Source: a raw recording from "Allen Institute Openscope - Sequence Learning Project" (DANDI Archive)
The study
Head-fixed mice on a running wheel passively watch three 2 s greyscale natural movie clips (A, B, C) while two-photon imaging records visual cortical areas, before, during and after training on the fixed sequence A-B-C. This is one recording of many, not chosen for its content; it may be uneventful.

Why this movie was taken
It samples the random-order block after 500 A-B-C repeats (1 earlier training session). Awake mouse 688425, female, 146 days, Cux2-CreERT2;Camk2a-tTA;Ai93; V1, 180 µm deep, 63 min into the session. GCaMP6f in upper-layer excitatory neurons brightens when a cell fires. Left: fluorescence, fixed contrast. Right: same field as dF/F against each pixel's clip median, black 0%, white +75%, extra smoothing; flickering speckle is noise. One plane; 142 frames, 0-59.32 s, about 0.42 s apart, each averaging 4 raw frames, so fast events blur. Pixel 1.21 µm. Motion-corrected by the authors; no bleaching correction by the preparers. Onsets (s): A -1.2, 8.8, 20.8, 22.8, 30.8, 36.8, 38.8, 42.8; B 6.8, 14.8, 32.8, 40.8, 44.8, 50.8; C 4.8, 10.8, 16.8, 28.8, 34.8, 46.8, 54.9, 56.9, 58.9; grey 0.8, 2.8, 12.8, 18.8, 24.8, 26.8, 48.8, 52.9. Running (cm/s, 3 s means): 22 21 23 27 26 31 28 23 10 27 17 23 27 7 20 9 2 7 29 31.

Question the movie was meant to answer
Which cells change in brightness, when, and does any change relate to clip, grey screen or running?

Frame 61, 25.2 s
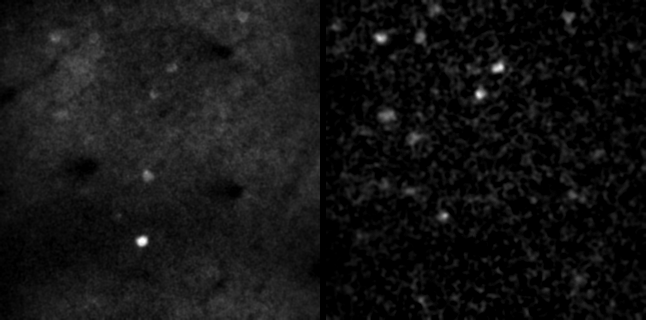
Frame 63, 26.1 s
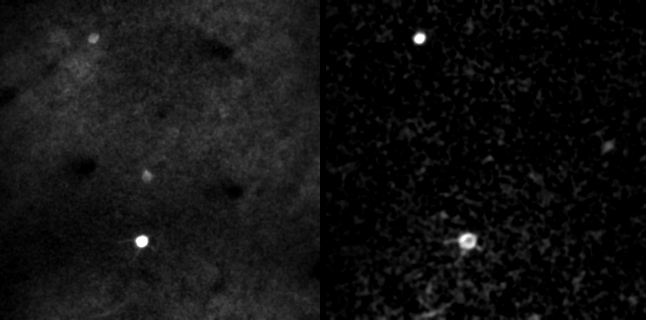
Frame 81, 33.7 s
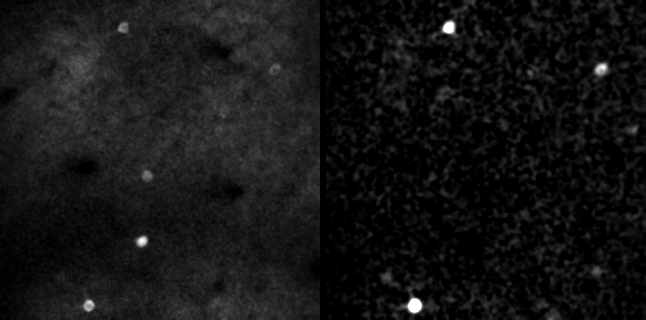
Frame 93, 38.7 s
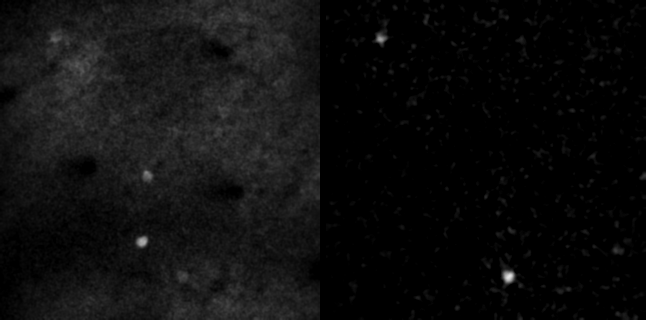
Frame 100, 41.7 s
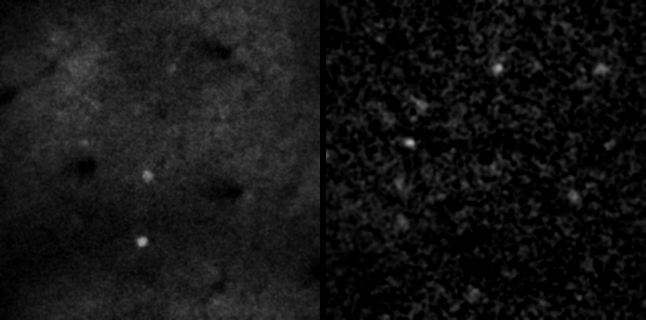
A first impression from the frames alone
A pair of neurons that fires in slow-running stretches rather than in any one clip. The same two positions light up together at 25.2 s (0.4 s into grey after A) and at 47.1 s (0.3 s into C). One is also up at 41.7-42.1 s (B). The other is up at 48.8 s (C to grey), weakly at 51.7 s, and at 52.6 s (late B). No single clip moment fits these times. Nearly all fall in the 3 s windows with mean running of 10 cm/s or less (24-27, 39-42, 45-54 s); 42.1 s is just past one such window. I see neither cell clearly active in the displayed fast-running frames. Established: locomotion changes gain in mouse V1, and some V1 cells are suppressed by running. Inference: these two may prefer slowing or stillness, which a population count of active cells would hide. Several events also sit near clip changes, so a clip-boundary response is the main rival. This was noticed after the fact, with few slow bouts.

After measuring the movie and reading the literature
Two clip-C brain cells respond more during slow running
Two neighbouring nerve cells in one mouse's visual cortex brightened more often and more strongly when the mouse ran slowly, in two recordings three days apart, and part of their activity followed one film clip.

Mouse visual cortex cells often respond more when the animal runs, but some respond less. The first reader picked two neighbouring upper-layer cells that seemed to fire only when the mouse slowed, whatever the clip. I measured both in every frame.

The reported events are real: both cells brighten at 25.2 and 47.1 s by 64-140% against noise of 7-10%. But the first reader saw only some frames. In the others each cell also fires twice during faster running: P at 5.5 and 11.4 s, Q at 30.7 and 36.6 s. All four fall at clip C, early for P and late for Q. So 'never in fast running' is wrong, and 'no clip moment' is partly wrong.

The slow bias remains. A quarter of the frames carry 70% and 79% of the event signal. That is weak alone, because the pair was chosen for it. The same field recorded three days later contains both cells. There 90% and 95% of event signal falls in the slow fifth of the movie. It has only one slow bout, so each cell's shift test gives p = 0.09, and the two together 0.014 after clip phase is removed. Only four and two of 169 cells are more negative. Over both movies, with clip phase removed, P and Q are the two most negative of 165 cells. A linear time trend, or dropping any one of the four bouts, does not remove this.

Several results go against a simple story. P is silent through 48-54 s, the slowest stretch. P's preference for C is absent in the main movie's fast running (p = 0.37) though clear in the later one (p = 0.0002). Q prefers late C in both (p = 0.003 each), yet crosses threshold in none of four fast C clips in the later movie. Four of five slow C presentations belong to one bout, so the slow-fast comparison within C overstates certainty. The field has no excess of slow-preferring cells. A clip-boundary response is not above chance.

Seen: a slow bias in two of two cells in two of two movies, over four bouts in one mouse. Untested: whether speed, arousal or gaze is the cause, and any mechanism; full-rate speed, pupil and the whole session were not available. Frame averaging and 3 s speed bins blur timing but cannot create cell-shaped events; the short excerpt is the main weakness.

Nothing here is new in kind. Allen data already show V1 cells whose activity falls with speed, and single-cell locomotion modulation is stable over two weeks. The dataset record does not mention it.

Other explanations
A) Clip-driven cells with slow bias from overlap of C with slow bouts (about 13%). For: in rec_16015346 four successive C clips fall in the one slow bout. Against: the bias survives the clip-phase template, and non-C presentations also show it.

B) Gaze, pupil or another state change that accompanies slowing (about 10%). Not testable here; cannot be excluded.

C) Clip-boundary response whatever the speed (about 5%). For: P's five main-movie events all begin within 0.6 s of an onset. Against: event signal within 0.5 s of a boundary is 63% and 69% v 49% expected, p 0.39 and 0.08.

D) Slow bias with no clip preference, as first read (about 6%). For: P's main-movie events do not favour C (p 0.37). Against: Q in both movies and P in the later one do; P silent at 48-54 s.

E) Imaging or display artefact (about 1%). Averaging 4 raw frames blurs timing by about 0.4 s, and 3 s speed bins blur the speed; neither makes a cell-shaped transient. The clip-median baseline scales amplitude only. The 59 s excerpt is the real risk: 4 bouts in total.

Selection: main movie has 18 of 185 cells negative at p < 0.05, shift-null 95th percentile 19, so no excess. 3 of 165 cells have r < -0.25 in both movies, two being P and Q.

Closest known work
Nearest: PMC8967903 (opened; Allen two-photon data). Same: V1 has many cells negatively tuned to running, its Fig. 1b caption names a monotonically decreasing VISp layer 2/3 example, and trends hold for natural stimuli. Differs: population survey without A-B-C clips; in its grating analysis negatively tuned cells mostly lose response to least-preferred stimuli, whereas P and Q also respond less to C.

PMC5289925 (opened). Same: single V1 excitatory cells have locomotion correlations from -0.30 to 0.81, stable over 14 days (r 0.64, n 383). Differs: the passages read concern size and surround tests, not movie clips.

PMC5030095 (opened): excitatory V1 cells on average increase with locomotion. PMC9512619 (opened): a 'Depressed' class (21.3%) during fidgets; different behaviour. PMC7618321: abstract only.

What is left as new: only this instance, two neighbouring cells and these clips.

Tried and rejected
Image motion: unrelated to speed in the main movie; in the later movie r(displacement, speed) = -0.27 with SD 0.16 px, too small for cell-shaped events. Clip boundary: not above the shift null. Slow drift in time: does not remove the effect. Field-wide slow preference: median cell r about 0 and negative counts within the null in three V1 movies. A check returned no output and was rerun as checks. The AM movie was opened and averaged only.

